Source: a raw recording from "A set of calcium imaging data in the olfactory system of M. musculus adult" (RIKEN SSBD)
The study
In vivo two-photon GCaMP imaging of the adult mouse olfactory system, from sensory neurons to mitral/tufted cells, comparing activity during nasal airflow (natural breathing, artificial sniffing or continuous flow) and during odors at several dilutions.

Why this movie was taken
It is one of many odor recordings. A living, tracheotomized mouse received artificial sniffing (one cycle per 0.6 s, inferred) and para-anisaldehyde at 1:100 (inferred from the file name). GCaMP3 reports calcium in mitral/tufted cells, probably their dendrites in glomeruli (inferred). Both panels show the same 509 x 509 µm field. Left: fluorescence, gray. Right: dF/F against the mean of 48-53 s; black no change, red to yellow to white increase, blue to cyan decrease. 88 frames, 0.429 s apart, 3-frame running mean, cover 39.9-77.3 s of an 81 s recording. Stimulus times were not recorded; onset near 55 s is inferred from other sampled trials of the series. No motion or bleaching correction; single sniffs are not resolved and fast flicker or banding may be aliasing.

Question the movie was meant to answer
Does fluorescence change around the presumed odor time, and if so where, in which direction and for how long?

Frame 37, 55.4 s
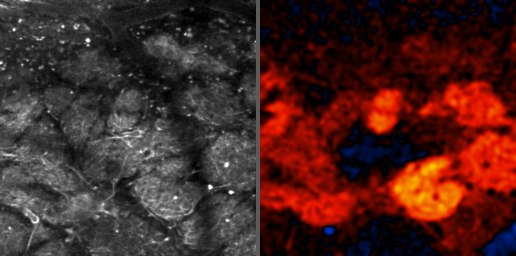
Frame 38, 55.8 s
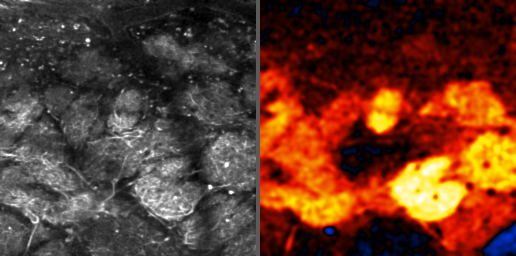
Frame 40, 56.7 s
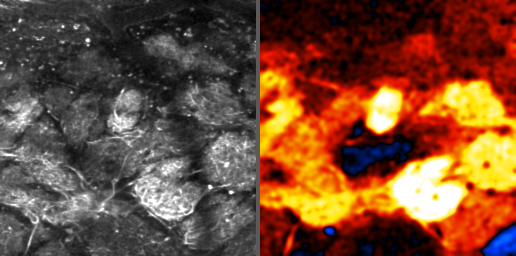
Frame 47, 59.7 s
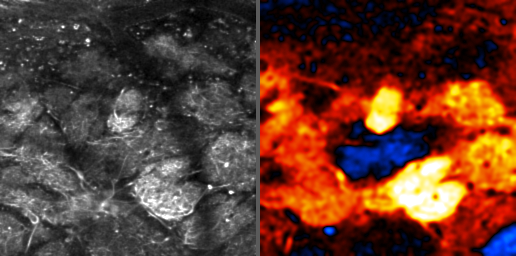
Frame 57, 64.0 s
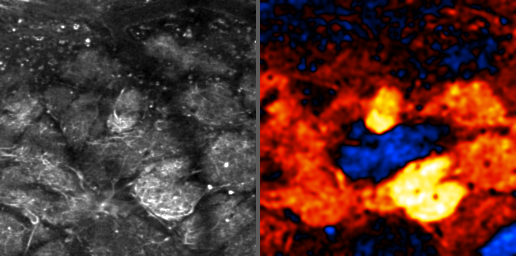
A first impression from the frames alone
Odor suppresses two glomeruli with different onset kinetics, one at once and one gradually. Seen: the corner glomerulus is clearly below reference in the first odor frame (55.4 s) and stays there. The central glomerulus is near reference at 55.8 s, low only in its middle at 56.7 s, and deepens and widens until about 64 s while its excited neighbours weaken. The side facing the right-hand glomeruli changes from faintly raised to low during presumed constant odor. Inference: there may be two routes to suppression. A fast one could be direct quieting of sensory neurons or feedforward inhibition. The slow one could be building inhibition, or inhibition unmasked as weak excitation adapts. Out-of-focus light from strong neighbours could hide early suppression in the central glomerulus and mimic a slow onset.

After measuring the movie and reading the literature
One odor quiets two glomeruli at different speeds
In three of three recordings of one spot in a mouse's smell center, the same odor dimmed one unit within about a second and dimmed most of a second unit over several seconds; the cause, possibly just a weak excitation fading on top of quick suppression, was not tested.

Mitral and tufted dendrites fill each glomerulus, and some are already active with clean-air sniffs. Here a central glomerulus and one cut by the lower right corner fluctuate before odor at 0.285 cycles per frame, the alias expected for a 0.6 s sniff. Para-anisaldehyde excites most neighbours and lowers these two.

The observation holds in 3 of 3 trials of this one field. The corner loses 34-41% within about a second and stays near there. The central core is 6-8% down at 56.7-57.5 s and 24-27% down by 64-67 s; its upper-right part starts slightly raised and ends about 20% low. Averaging three frames blurs timing by about half a second, too little to make a change over several seconds. Saturation, drift and bleaching do not explain it.

Bright neighbours could hide early suppression. I therefore followed the fine dendritic texture, which smooth light does not alter (simulated). Texture falls at once in the corner and gradually in the core and upper-right part, in every trial, also after allowing for sub-pixel shifts. By patch, 10 of 14 central patches are gradual in all trials; four, mainly at the left edge, have an early drop. So gradual onset describes most of the central glomerulus. Foreign light does add to the raw mean: cenR looks raised early while its texture does not.

The cause is untested. My preferred reading is early suppression in both glomeruli, masked in the centre by an excitation that fades. Core sniff modulation falls early while texture is down only 10-17%, and an excitation-like component follows the centre's own fine structure. Against it, the simple form predicts too deep an undershoot at odor offset, and a change of sniff phase could account for part of the lost modulation. Slowly building inhibition fits equally well: per-trial texture R2 is 0.85-0.96, against 0.79-0.94 for step plus excitation. An earlier pooled contrast favouring slow inhibition depended on one frame and is withdrawn. A floor in the corner, and overlapping excited neurites, also remain. Deciding would need a blank, dilutions, sensory-terminal imaging or local GABA block, none of them available.

The source paper was not found, so Figure S4 could not be checked. The nearest paper opened, PMC8059884, already reports suppressive and biphasic responses in mitral/tufted glomeruli; PMC8578712 attributes suppression that survives GABA-B block to feedforward inhibition. What is left is a repeatable side-by-side example in one field with one odor. The 'two routes' reading is possible but not shown.

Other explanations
1. Smooth out-of-focus light makes the whole slow onset: about 8%. For: the raw mean in cenR is +0.04 to +0.06 early when its texture is -0.05 to -0.07, so foreign light adds to the raw trace. Against: texture is still gradual; a symmetric haze kernel predicts similar haze for the near edge of the lower-middle glomerulus and the core, but fitted weights are 0.024 and 0.169. Light from excited neurites with shared texture above or below is not excluded.

2. One kind of inhibition in both, with the corner at a fluorescence floor hiding a slow part: about 15%. For: flat trace, small residual modulation. Against: needs far stronger drive in the corner to look like a step. Not excluded.

3. Motion, focus or bleaching: under 3%. Shift and blur simulations cost at most about 0.05 in the core and cenR at or above the measured drift. One control area did fall 0.04-0.11 late (topctl2), the other stayed within 0.05; neither approaches 0.32-0.42.

4. Odor concentration falling during the pulse: about 10% as the cause of the fading excitation. All excited areas decay together; no concentration record exists.

5. Change of sniff phase under aliasing: could explain part of the early fall in sniff modulation, since residual phase moves about 30-70 degrees; it cannot explain the mean decline.

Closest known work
NEAREST: PMC8059884 (opened): glutamate and calcium imaging on M/T tufts shows adapting, facilitating, purely suppressive (7.2%) and biphasic (3.5%) responses during odor; suppressed calcium nearly always went with suppressed glutamate. Same: diverse and biphasic suppression of M/T glomeruli. Left as new: only the side-by-side pair of sniff-modulated glomeruli with fast and gradual suppression by one odor, a descriptive instance.

PMC8578712 (opened): suppressive M/T calcium responses survive GABA-B block, disappear with glutamate blockers, read as feedforward inhibition; no onset-speed classes in passages read.

PMC6597857 (opened): suppression under artificial inhalation, visible only with enough baseline activity; per inhalation, not over seconds.

PMC7335155 (opened): sensory-neuron antagonism, but for mixtures.

PMC3610170 (opened): respiration-modulated M/T signals; no such pair in passages read.

PMC4585128 (seen in search only): habituation traced to reduced peripheral input; a lead for fading excitation.

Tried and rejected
Choosing between slow inhibition and step plus fading excitation by fit: rejected. The pooled R2 contrast of 0.95 against 0.57 vanishes per trial when one rise frame is left out (0.85-0.96 against 0.79-0.94). On ROI means step plus excitation is better in cenR (0.94 against 0.81) and slightly worse in the core (0.92 against 0.95).

Regression weights as a correction: rejected, they change with the window (core 0.17 against 0.26).

Uniform slow onset across the centre: rejected, 4 of 14 patches have an early component.

Symmetric diffuse haze as sole source: rejected; overlapping neurites not tested.

Lower-middle glomerulus as a further suppressed unit: texture falls about 10% quickly, but the mean varies (-0.01 to -0.09 late), so not claimed. The dim upper-right glomerulus also goes from raised to about zero or slightly negative; small.

